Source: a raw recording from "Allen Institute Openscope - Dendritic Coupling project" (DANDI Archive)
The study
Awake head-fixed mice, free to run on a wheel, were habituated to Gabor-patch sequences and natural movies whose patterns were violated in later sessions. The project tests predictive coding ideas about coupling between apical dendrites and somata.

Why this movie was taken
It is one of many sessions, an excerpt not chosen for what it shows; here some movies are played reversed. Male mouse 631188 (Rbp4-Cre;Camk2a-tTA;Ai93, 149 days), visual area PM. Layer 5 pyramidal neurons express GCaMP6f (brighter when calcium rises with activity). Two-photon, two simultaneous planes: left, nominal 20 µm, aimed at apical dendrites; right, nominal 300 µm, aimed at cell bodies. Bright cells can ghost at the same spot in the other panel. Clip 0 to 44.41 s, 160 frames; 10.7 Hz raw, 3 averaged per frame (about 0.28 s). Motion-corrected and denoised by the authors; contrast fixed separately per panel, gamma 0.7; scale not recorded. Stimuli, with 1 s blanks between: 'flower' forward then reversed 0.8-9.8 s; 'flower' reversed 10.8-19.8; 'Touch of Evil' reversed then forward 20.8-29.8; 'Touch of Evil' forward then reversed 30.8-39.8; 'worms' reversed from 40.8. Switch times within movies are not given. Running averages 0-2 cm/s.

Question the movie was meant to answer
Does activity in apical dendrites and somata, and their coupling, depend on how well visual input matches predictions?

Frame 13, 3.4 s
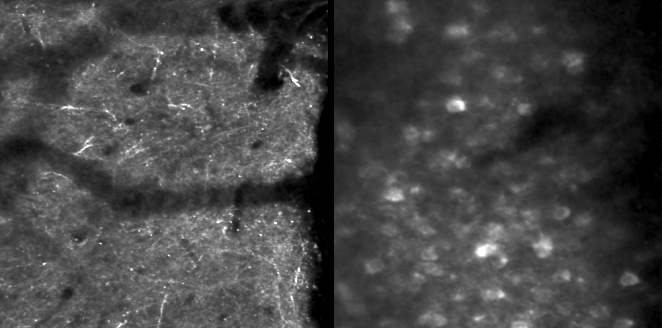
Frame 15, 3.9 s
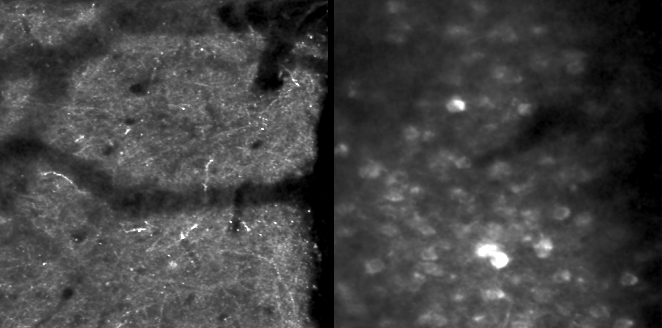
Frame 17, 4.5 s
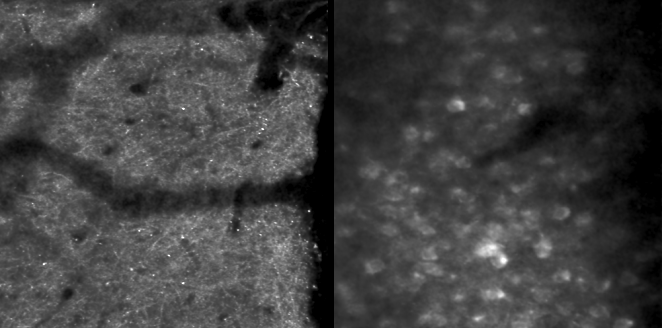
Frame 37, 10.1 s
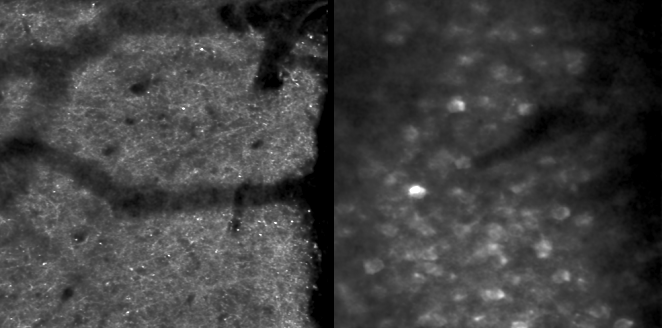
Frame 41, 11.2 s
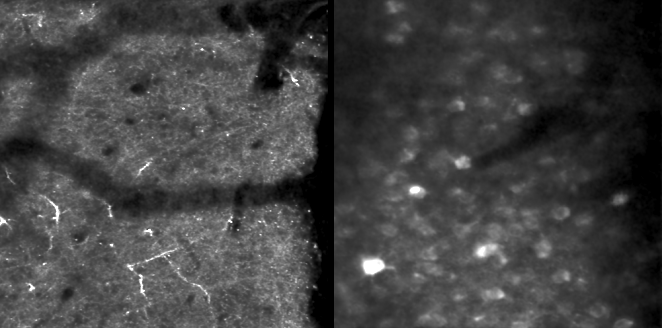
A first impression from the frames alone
The same cells recur in a similar order about 2.3-2.6 s after both 'flower' onsets, despite opposite playback. Seen: broad co-activations come 2.6 s after the forward-first onset (3.4 s) and 2.3 s after the reversed onset (13.1 s). The same mid-field soma, judged by position in the close-ups, is bright in both. The cell beyond the vessel tip flares in both, and the same cluster cell surges a few frames later (3.6 and 13.7 s). Some edge tuft branches also repeat. 'Touch of Evil' shows no broad co-activation at that delay. Inference: the order seems tied to time since onset, or to an internal sequence, more than to frame content. If each block is one 9 s pass with no early switch, the mirrored content would fall near 17.4 s, which is a lull. Chance, or similar-looking content in both directions, remains possible with one presentation each.

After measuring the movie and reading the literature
Some cells fire again after both flower onsets
Six or seven of 69 bright cell spots lit up again about 2.5 s into a flower film shown first forward and then reversed, but that overlap is within what busy periods can give by chance, so one showing of each cannot tie it to time since onset.

The test that would decide this, many forward and reversed 'flower' showings aligned by onset and by mirrored content, cannot be run: the excerpt holds one of each. It covers 480 of 42,277 raw frames. Selecting a busy stretch could create such a coincidence, and averaging three raw frames (0.28 s) blurs order. The authors' denoising could not be checked against unprocessed data.

What is seen: two broad bursts of somatic calcium peak 2.6-2.8 s and 2.3 s into the cycle. The three named somata join both, and 6-7 of 69 ROIs recur overall. In six the lag is 9.8-10.0 s with rank order kept. Mirrored time has no onsets, and 'Touch of Evil' has no burst at that delay. Motion and repeated frames do not explain it.

What speaks against a sequence: four of the six rise together, and most second-burst cells are new. Overlap tests gave p=0.035 to 0.056, but p=0.24 once each cell's activity rate was allowed for. A delay of 10 s ties with 28.2 s and trails 27.9 s. Tufts agree only slightly.

A second group gives context. Eight ROIs, seven after merging neighbours, light up just after the first 'flower' onset and again as 'Touch of Evil' ends, with map correlation 0.90 against 0.44 for the claimed pair. If the labels hold, groups can recur without a shared film or delay.

Several results go against my reading. The claimed lags are tighter (SD 0.07 against 0.50 s), and the second group's order tends to reverse, which shared content at mirrored times could also give. The claimed maps rank in the top 3% of window pairs. ROI 54 fired in five of five 'flower' showings across two sessions and none of five others, one partial. It may prefer this film, though it was found after the fact and fires later here.

Elsewhere, identical showings in the same mouse and field matched strongly (z=10.2), while forward and reversed 'flower' did not match by onset in two of two recordings. Those negatives are weak, since identical showings also failed in one of the two. Eight days earlier the cluster cell fired within half a second of onset, including in 'worms'.

Recurring ensembles, elapsed-time signals and time-locked movie episodes are in print; no paper on this dataset was found. The recurrence is partly confirmed; an order tied to time since onset is not supported. Cause is untested.

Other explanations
1. Time-since-onset or internal sequence independent of content (the reader's view): about 12%. For: tight lags, kept order, empty mirrored time. Against: p=0.24 with rates allowed for, no repeat in 658 or 966, absent in 'Touch of Evil', not reproduced in 888.
2. Stimulus features present early in both directions of 'flower', at least for ROI 54: about 25%. For: ROI 54, 5 of 5 'flower' and 0 of 5 other showings. Against: it rises about 0.5-1 s later here than in 888, is one cell found after the fact, and the rest do not follow. Stimulus frames and switch times are not available.
3. Arousal, eye or face movement driving both bursts: not separable, counted inside the best explanation. Running was 0-1 cm/s.
4. Motion, splice, display or bleed-through artefact: under 3%.
5. Rise kinetics: slow-rising cells look late both times, so preserved sub-frame order is weak evidence. Not tested separately.

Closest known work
Nearest to my explanation: PMC8376248 (passages opened): co-active ensembles recur in spontaneous and evoked activity of visual cortex L2/3 over weeks. Differs: layer, area, stimuli. Left as new: only an example in L5 of PM, not itself above chance by the rate-weighted test.
PMC13496207 (passages opened): stimulus-evoked dynamics in visual and parietal cortex carry elapsed time without prediction. Nearest to the reader's inference. Differs: brief audiovisual stimuli, ramps.
PMC8397750 (passages opened): V1 L2/3 cells give episodes precise in time within a repeated movie. Differs: identical playback, many repeats.
PMC10619982 (passages opened): scrambling frame order virtually abolished hippocampal but not visual-cortical movie selectivity. Differs: scrambling rather than reversal.
PMC10860604 (searched inside): sister dataset on pattern violation; no natural-movie passage found.

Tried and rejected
Mirrored alignment of blocks 1 and 2: r about 0.
Global lag scan: 28-31 s leads, not 10 s; restricted to block 1 cells, 10 s ties for second.
Splice, shift, ghost: rejected.
ROI independence: the six or seven claimed ROIs stay separate; 70 and 72 merge in the other group; 69 ROIs become 68.
Cross-session identity for ROIs 15 and 77: unreliable, seed footprints in 888 lie about 8 px off; 24, 54 and 81 match well.
Cell-identity shuffle as the only null: too lenient, since unrelated movie pairs reach z=5.8-6.0.
My first wording that ROI 81 answered one 'worms' showing: corrected, it rose in two (0.15, 0.30) and not in the third 'flower'.
Registration failed once, redone in a check.

